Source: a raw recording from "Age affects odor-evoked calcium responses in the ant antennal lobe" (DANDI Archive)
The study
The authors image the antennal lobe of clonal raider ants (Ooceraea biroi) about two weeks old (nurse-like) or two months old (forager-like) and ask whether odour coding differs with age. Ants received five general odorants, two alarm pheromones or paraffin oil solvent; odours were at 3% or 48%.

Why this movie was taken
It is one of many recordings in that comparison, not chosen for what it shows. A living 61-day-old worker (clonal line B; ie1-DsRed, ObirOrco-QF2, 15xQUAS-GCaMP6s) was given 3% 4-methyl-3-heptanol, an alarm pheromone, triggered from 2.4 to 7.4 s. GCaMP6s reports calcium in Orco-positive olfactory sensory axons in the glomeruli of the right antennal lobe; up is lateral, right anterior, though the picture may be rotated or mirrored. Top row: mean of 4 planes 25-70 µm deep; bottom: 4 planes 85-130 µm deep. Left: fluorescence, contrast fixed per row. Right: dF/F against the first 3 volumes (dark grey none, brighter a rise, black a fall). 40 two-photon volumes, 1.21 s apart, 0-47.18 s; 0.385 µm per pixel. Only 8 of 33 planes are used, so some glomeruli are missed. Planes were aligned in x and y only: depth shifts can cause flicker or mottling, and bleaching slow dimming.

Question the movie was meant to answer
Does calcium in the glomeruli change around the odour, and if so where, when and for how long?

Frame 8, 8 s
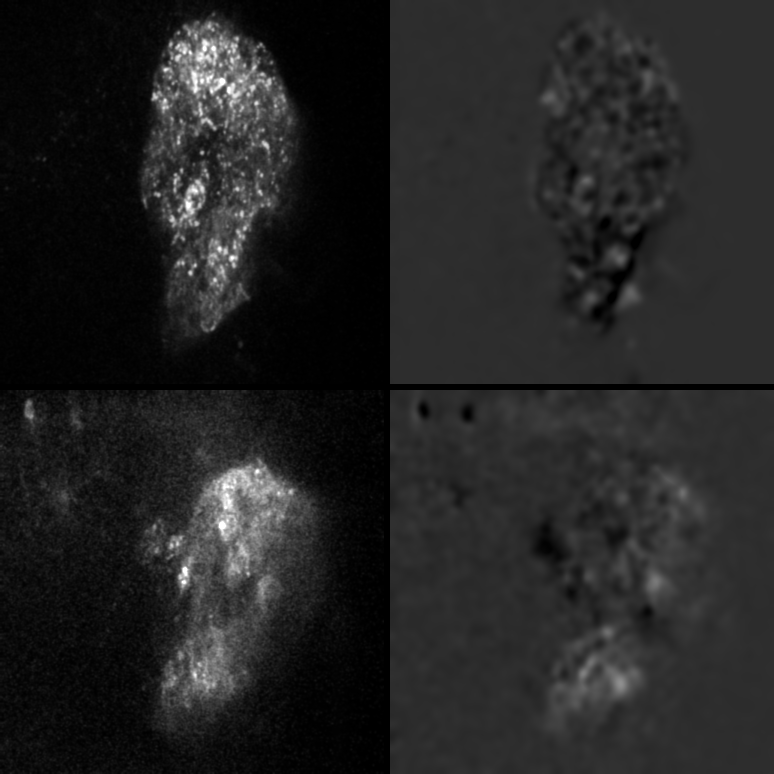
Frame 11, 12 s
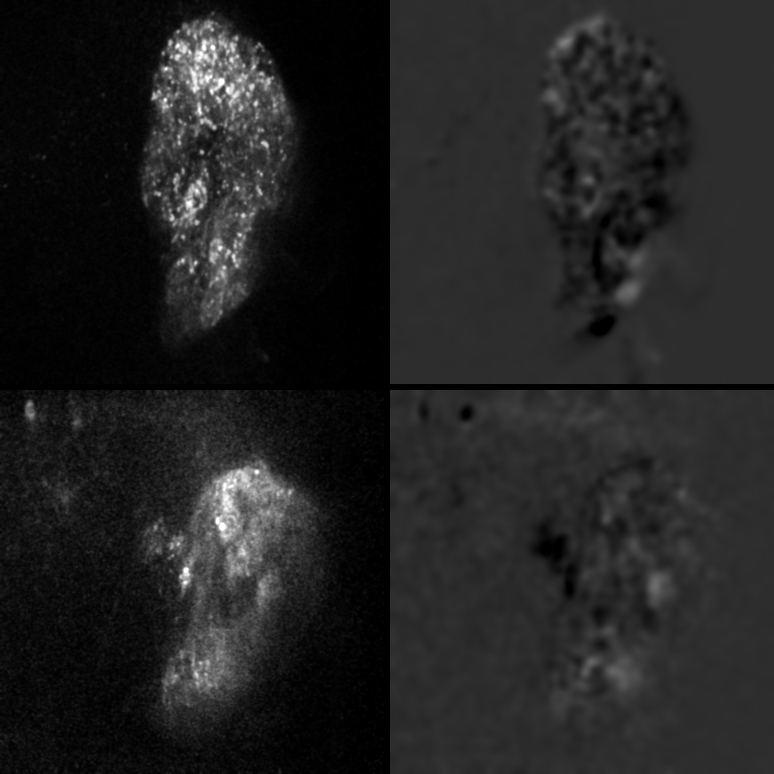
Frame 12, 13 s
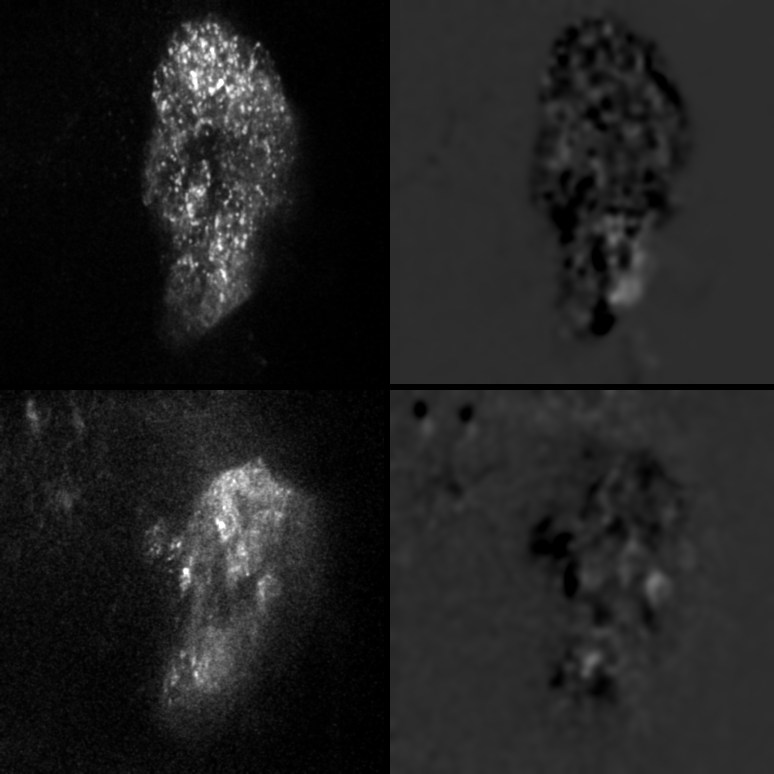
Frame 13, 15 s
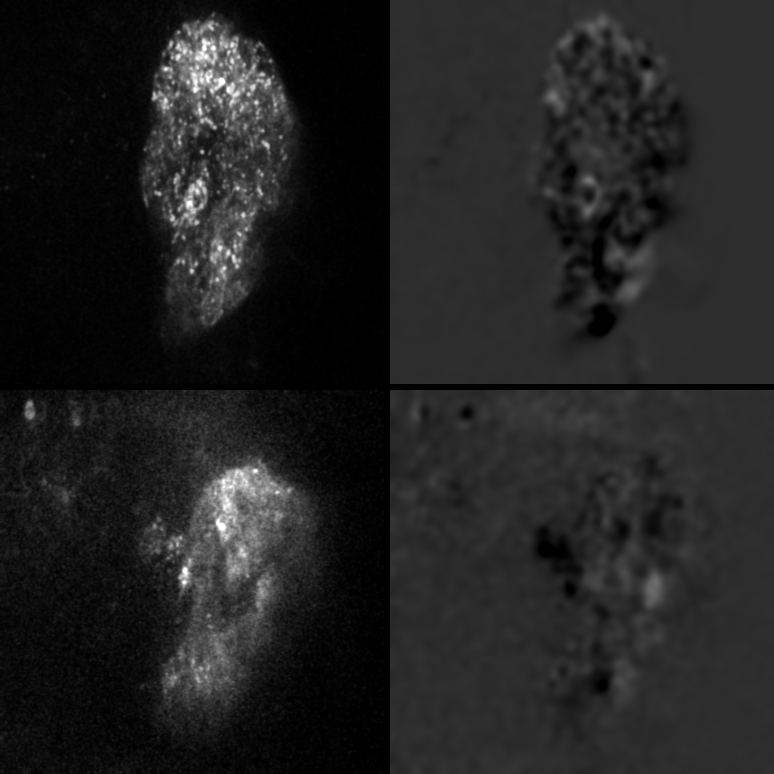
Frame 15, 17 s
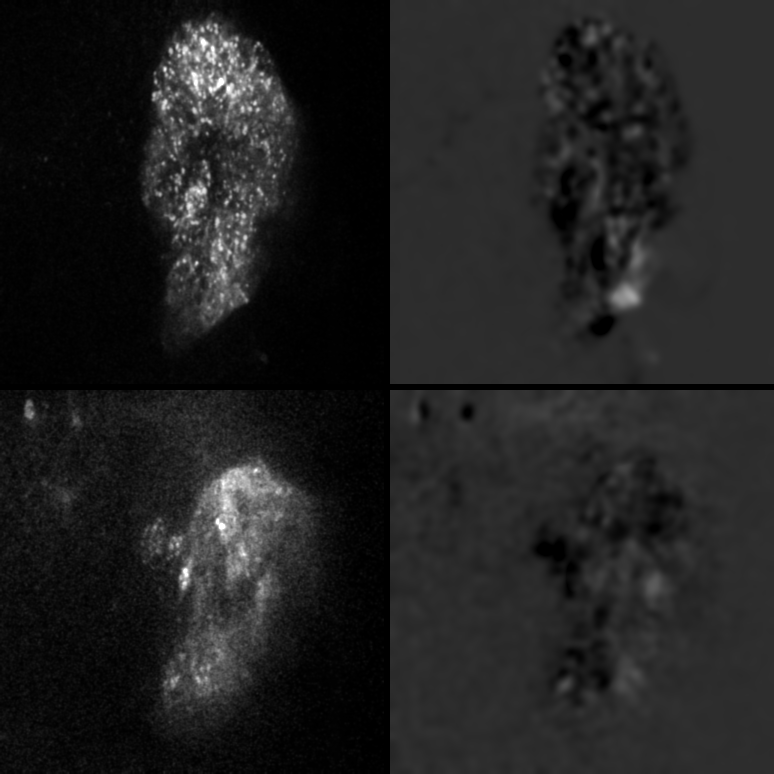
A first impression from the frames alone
One glomerulus-sized terminal patch stays raised for about 39 s after a 5 s alarm-pheromone pulse. Seen: the patch is faint at 7 s, clear at 8 s (about 30% in the notes), brightest near 22 s (about 46%) and still raised at 47 s. Neighbouring signals repeatedly reverse sign, but this patch does not clearly drop below baseline. Known: GCaMP6s clears in seconds once calcium entry stops. Inference: lingering odour, prolonged sensory firing or slow presynaptic calcium clearance holds one alarm-responsive glomerulus on. The notes report rises at the same site in two other recordings of this ant. Persistent depth displacement could still contribute, because the patch alternates between a clump and a streak.

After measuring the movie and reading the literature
Alarm-scent glomerulus fades slowly over tens of seconds
In an old raider ant, one small smell-processing spot brightened after the start of a five-second alarm-scent pulse in all three recordings examined and stayed bright for about 20 seconds or more, but only one of the three kept it to the end, and no solvent trial or full correction for brain movement could be done.

Odours reach the ant brain through sensory axons that end in small balls called glomeruli. The first reader saw one glomerulus-sized patch brighten after a 5 s alarm-pheromone pulse and stay bright to the end.

What could not be tested comes first. There is no solvent trial, and only 8 of 33 planes are present, aligned sideways but not in depth. A glomerulus moving into a sampled plane would brighten. The depth adjustment I could run went against the main movie: four anatomical components predict 72% of the trace, and the remaining response is 6%, not significant. That test can also erase true signal, and all eight frames nearest to baseline in anatomy are raised by 13-48%.

The brightening is there. At a fixed disc it averages 30% over frames 8-12, 39% over 13-20, 27% over 29-32 and 14% over 37-40, and is above baseline in all 33 frames from frame 8. Six of 492 distant discs do that too. The tail depends on where the disc sits: 23% on the left, 6% on the right. Its flicker is shared with a distant spot (r=0.71). So 'raised for 39 s' is literally true of this trace, but the last ten seconds are weak evidence.

With the position fixed in advance, the site rises in 3 of 3 recordings of this ant, one with the related ketone, above at least 98.8% of distant discs up to frame 28. The rise lasts to the end in 1 of 3; the other two return to baseline in raw signal, though they remain about 10% above their dimming lobes. At the same panel position, 2 of 3 other ants rise slowly, one of them to 48% 3-hexanone; the third, given the same pheromone at the same dose, shows nothing. Glomeruli are not matched between ants.

The source study measures such responses routinely: it takes its peak at frames 9-14, sums frames 6-40, and reports a slow decline of one alarm glomerulus to 3-hexanone in old ants. Receptor-axon calcium outlasts odour in flies, and some fly receptors fire for minutes after a brief pulse. What is left as new is a single-ant description of off-time at 3%.

My judgement, by inference: an ordinary odour response of an alarm-responsive glomerulus with slow, motion-distorted decay, about 70%; depth motion alone, about 20%; neural or calcium persistence beyond the odour, about 10%. The cause of slowness is untested. Solvent trials in this ant, registration of all planes, and odour timing at the antenna would decide.

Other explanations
1. Depth displacement alone makes the main-movie rise: about 20%. For: 72% of the trace predicted by anatomy, adjusted amplitude not significant, r=0.71 shared flicker, elongation change. The same elongation-brightness correlation occurs in all five movies measured (r -0.53 to -0.75), so an activated rim is equally possible. Against: 3 of 3 recordings of this ant rise at the same site after onset; matched frames raised.
2. Persistent firing or presynaptic calcium that outlasts odour at the antenna: about 10%, and this is the novel case. For: raised about 20 s after the pulse in the main movie and other6. Against: raw return to baseline by about 35 s in 2 of 3 recordings of this ant; slow decay also after a general odorant in another ant, where 23 of 477 distant discs also stay up to the end, so not specific to alarm odour.
3. Lingering odour versus slow receptor shut-off, within the best explanation: undecided, no odour measurement at the antenna.
4. Bleaching, saturation or display scaling: rejected for the rise. Bleaching or drift could hide a tail in other4 and other6, whose lobes dim.

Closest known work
Nearest: PMC11265976 (opened). Same dataset, neurons, odours and age; time series of alarm glomeruli and a slow decline of PG_b to 3-hexanone. Differs: 48% in captions, averages, no off-time for a 3% pulse. Left as new: only a single-ant description of a slow off-time at 3%.
PMC10334690 (Hart 2023, the earlier alarm-glomerulus study): tried, not in the open collection, so it may already show this.
PMC2841603 (opened): carpenter-ant projection neurons mostly return over several seconds, some prolonged tonic; second-order cells, 1 s odour.
PMC5960692 (opened): fly receptor-axon calcium outlasts a photoionisation-checked odour pulse; seconds, other odours.
PMC4735300 (opened): some odorants make a fly receptor fire for minutes after 0.5 s, receptor-specific; electrophysiology, not pheromone.
PMC13733831 (opened, abstract-length text): spontaneous activity in pupal raider-ant sensory neurons; no odour.

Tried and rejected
Corrections to my first version. (a) I wrote that the depth-adjusted test detects the site 'outright in three of four other movies'. By amplitude at tau 30 s it is 4 of 4, by t value other6 fails a 5% cut, and at tau 10 s other6 fails. Positions in all four were chosen after looking, so this is supporting evidence only. (b) I called the tail unexceptional from one disc; the sweep shows it runs from the 63rd to the 97th percentile by position. (c) Position-fixed tests were added, including other2, which was negative.

Lobe-mean normalisation keeps the rise but cannot correct depth. Principal-component regression can absorb real signal when only four baseline volumes exist; it shrinks the main amplitude from about 29% to 3-20% depending on the model. It also gives other4 14-22% late when raw is near zero, so its late traces were not used. A 20 px disc still shows the rise, peak 37%.

Could processing make it? Partly. Each row is a mean of four planes 15 µm apart, aligned only in x and y, so a glomerulus moving into a sampled plane would brighten as seen here. Baseline is only the first volumes, so a start at an unrepresentative depth would give a lasting offset. Eight of 33 planes cannot exclude either.

